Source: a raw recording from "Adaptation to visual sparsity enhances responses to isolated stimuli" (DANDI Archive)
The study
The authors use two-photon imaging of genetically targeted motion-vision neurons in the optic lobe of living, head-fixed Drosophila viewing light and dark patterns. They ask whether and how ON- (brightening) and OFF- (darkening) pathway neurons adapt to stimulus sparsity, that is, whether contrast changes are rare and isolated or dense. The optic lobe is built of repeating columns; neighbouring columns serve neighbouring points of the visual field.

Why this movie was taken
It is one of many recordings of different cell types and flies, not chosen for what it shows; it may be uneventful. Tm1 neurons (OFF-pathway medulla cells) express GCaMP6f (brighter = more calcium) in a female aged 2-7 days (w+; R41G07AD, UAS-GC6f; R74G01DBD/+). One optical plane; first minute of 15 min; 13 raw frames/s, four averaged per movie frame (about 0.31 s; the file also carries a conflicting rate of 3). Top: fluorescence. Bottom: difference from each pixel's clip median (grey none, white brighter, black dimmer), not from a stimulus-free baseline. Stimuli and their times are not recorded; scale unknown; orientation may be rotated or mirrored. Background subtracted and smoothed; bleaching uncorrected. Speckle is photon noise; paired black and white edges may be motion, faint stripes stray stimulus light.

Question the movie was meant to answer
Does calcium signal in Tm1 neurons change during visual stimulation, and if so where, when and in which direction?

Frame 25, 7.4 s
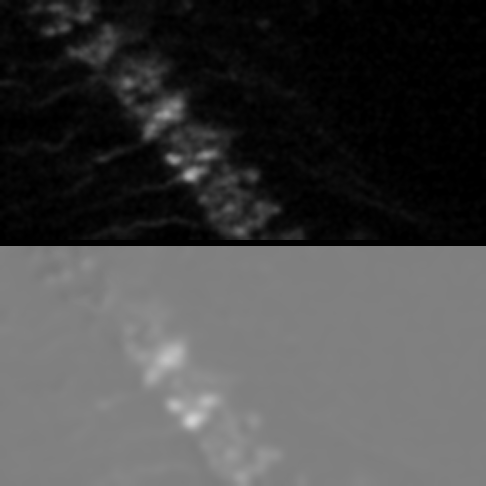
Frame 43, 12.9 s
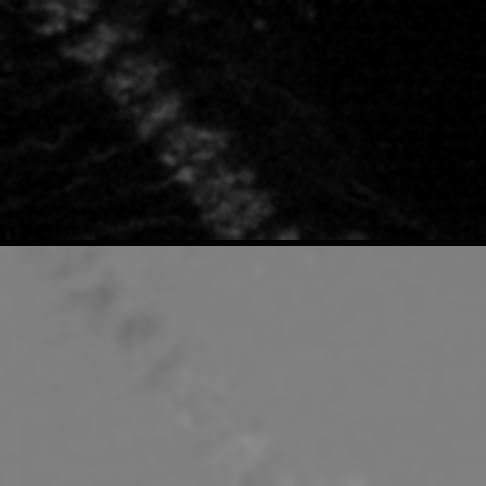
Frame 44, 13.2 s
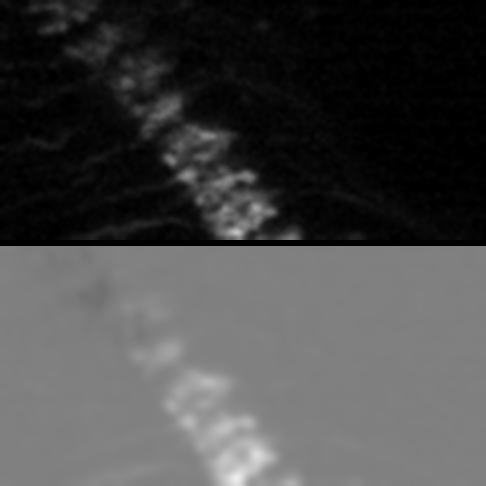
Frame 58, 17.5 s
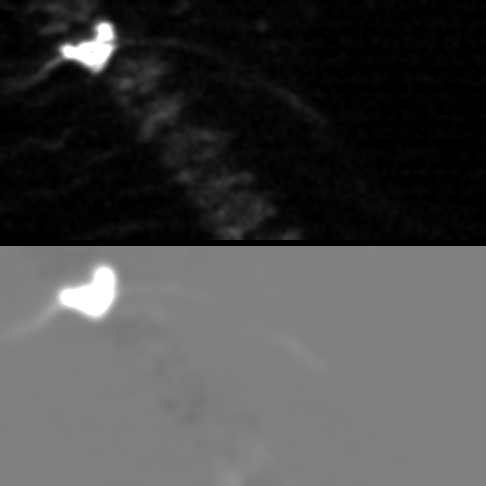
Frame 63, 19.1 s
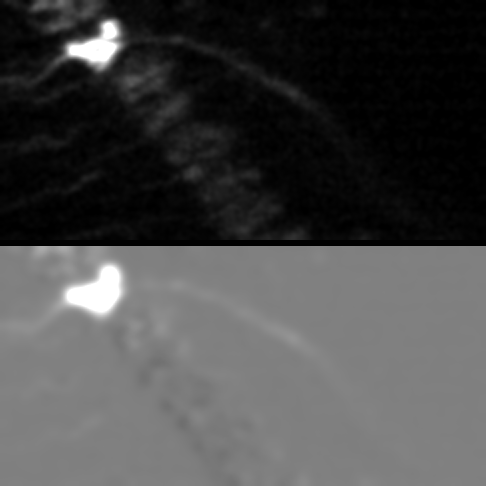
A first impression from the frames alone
Waves toward the end cluster alternate between including and skipping the outermost column, hinting at a cycle of about 24 s. Seen: the outermost Tm1 cluster stays near its median in the waves at 7.4, 31.7 and 55.7-56.9 s. It takes part in those at 19.1-19.7 s (already moderately raised at 19.1 s) and 43.7 s (strongly). The five same-direction waves therefore go skip, join, skip, join, skip. The onset intervals hint at the same split. From a wave toward the outermost cluster to the next reverse wave is 20 frames when the outermost joins, and about 20-21 when it is skipped. Inference: the back-and-forth sweep may be part of a longer sequence of four conditions, for example edges at different orientations, heights or extents, so that only every other one crosses that column's receptive field. Otherwise the outermost cell may alternate in responsiveness, for example through slow recovery. With five events and an after-the-fact pattern, chance is about 1 in 16, so this is a lead only.

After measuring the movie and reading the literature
Edge column answers every other same-way sweep
In one fly, the outermost group of dark-detecting visual neurons reacted to the second and fourth but not the first, third or fifth of five sweeps of activity, too few to tell a hidden stimulus cycle from chance.

What cannot be tested comes first. The stimulus log is absent, only one of 15 minutes is available, and 0 of 5 other movies has a comparable wave train. So the claimed 24 s cycle stands on five events in one cluster of one fly.

Tm1 cells report darkening in a small patch of the visual field, so a dark edge crossing the display should light neighbouring columns in turn. Nine waves cross this row about every 20 frames, after a display came on at about frame 14. That moving edges drive them is inference.

The observation holds. In five waves labelled as running towards the end cluster, the outermost cluster rose by 0.29, 1.17, 0.15, 1.77 and -0.04 of its resting level: 2 joins, 3 skips, in alternating order. Response area and the unregistered signal agree, and nothing is saturated, so frame averaging, registration or display scaling did not make the order. The one-minute excerpt does limit it to five waves. The rest of the row answered every time, and the outermost cluster answered all 4 reverse waves.

It is less clean than stated. Skips are graded, the first shares weakness with two neighbours, the second-wave join starts a frame early, and direction is barely resolved in 2 of the 5.

Evidence on a cycle is split. Against: in clusters A-E the proposed grouping of forward waves ranks worst of ten on peak amplitude, and speed does not alternate. For: reverse waves alternate weak, strong, weak, strong along the whole row, though this is best of only three groupings; for the outermost cluster the grouping is best of 30 under several baselines and fifth under another.

Other causes fare unevenly. Recovery is not supported: recent activity correlates positively, not negatively, with response, and neither history test is significant. Loss of focus is not supported, since structure is preserved during skips. Lateral movement is a live rival: shifts are larger in both forward joins than in all three skips, but a strong reverse response occurs with little shift. General noise is not the whole story either: this cluster is much less reliable than B-E for forward waves but similar for reverse ones.

The nearest paper opened, PMC8371135, shows confined Tm1 receptive fields for dark bars, and PMC10103069 shows retinal movements that shift receptive fields. Either could make an end column respond unevenly. What remains is a skip-join order in five sweeps. I favour uneven recruitment without a demonstrated cycle, at about even odds.

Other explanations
1. Four-condition stimulus cycle of about 24 s; about 27%. For: O's forward order, row-wide reverse alternation, best of 30 groupings for O under several baselines. Against: forward waves elsewhere in the row do not group this way; wave speed does not alternate (slopes 0.04, 0.21, 0.51, 0.34, 0.58 frames per 100 px). Stray-light stripes show the display starting at about frame 14 but carry no clear 20-, 40- or 80-frame rhythm.

2. Brain or eye movement accompanying joins; about 13%. For: lateral shift at the peak is larger in both forward joins (-4.4, -5.6 px) than in the three skips (-2.9, -2.4, -2.9 px). Against: the strong reverse response at 84 has only -2.8 px; over nine waves the rank correlation is about 0.5 (worked by hand from a check, not significant). O stays in focus during skips: structure correlation 0.93, 0.89, 0.85 (0.78, 0.89 at joins), so loss of focus is not the cause. Registration may itself be pulled by activity. Retinal movement (PMC10103069) is possible but untested.

3. Slow recovery or adaptation; about 5%. For: each O peak against the previous wave's peak, rho -0.33 (p 0.42) over eight waves and -0.8 over four forward ones. Against: against O's activity in the preceding 6-18 frames rho is positive, 0.40-0.47 (p 0.21-0.29), the wrong sign for fatigue.

4. Processing artefact or glare; about 5%. Averaging four raw frames could move a brief peak between frames, but areas agree; registration and the top crop do not create the order. Glare from the surging neighbour may add to the frame-64 join, though O's own structure brightens.

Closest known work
Nearest: PMC8371135 (opened, passages): GCaMP6f imaging of Tm1 with positive responses to dark bars in a confined patch of screen and none to bright bars; a few Tm9 cells decrease to OFF flashes, probably because their receptive fields lie off the screen. Same: Tm1 OFF responses and limits set by the receptive field. Left as new: only the skip-join order of one column over five sweeps.

PMC10103069 (opened, passages): retinal muscles move the retina spontaneously and with visual motion, shifting receptive fields. Same: a route to uneven recruitment. Different: other cell types, no alternation.

PMC3466426 (not opened, abstract only): orientation selectivity in blowfly medulla calcium signals; different species.

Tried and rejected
- Autocorrelation of O at 20, 40, 60, 80 frames: no clear peak.
- Alternation index along the row: positive in the O bins, marginal (0.13) at the S/A boundary, negative elsewhere.
- Stimulus timing from stray-light stripes: detects display onset (stripe SD 2.65 before, 7.59 after; a positive control), gives no sweep timing.
- Baseline-subtracted amplitude at 162: misleading after the burst, replaced by peak above resting level.
- Wave speed and intervals as markers of alternating conditions: not supported or too small.
- History dependence: not significant, and of opposite sign in the two tests.
- My earlier statement that lateral motion does not sort the waves: withdrawn; it does sort the five forward ones.

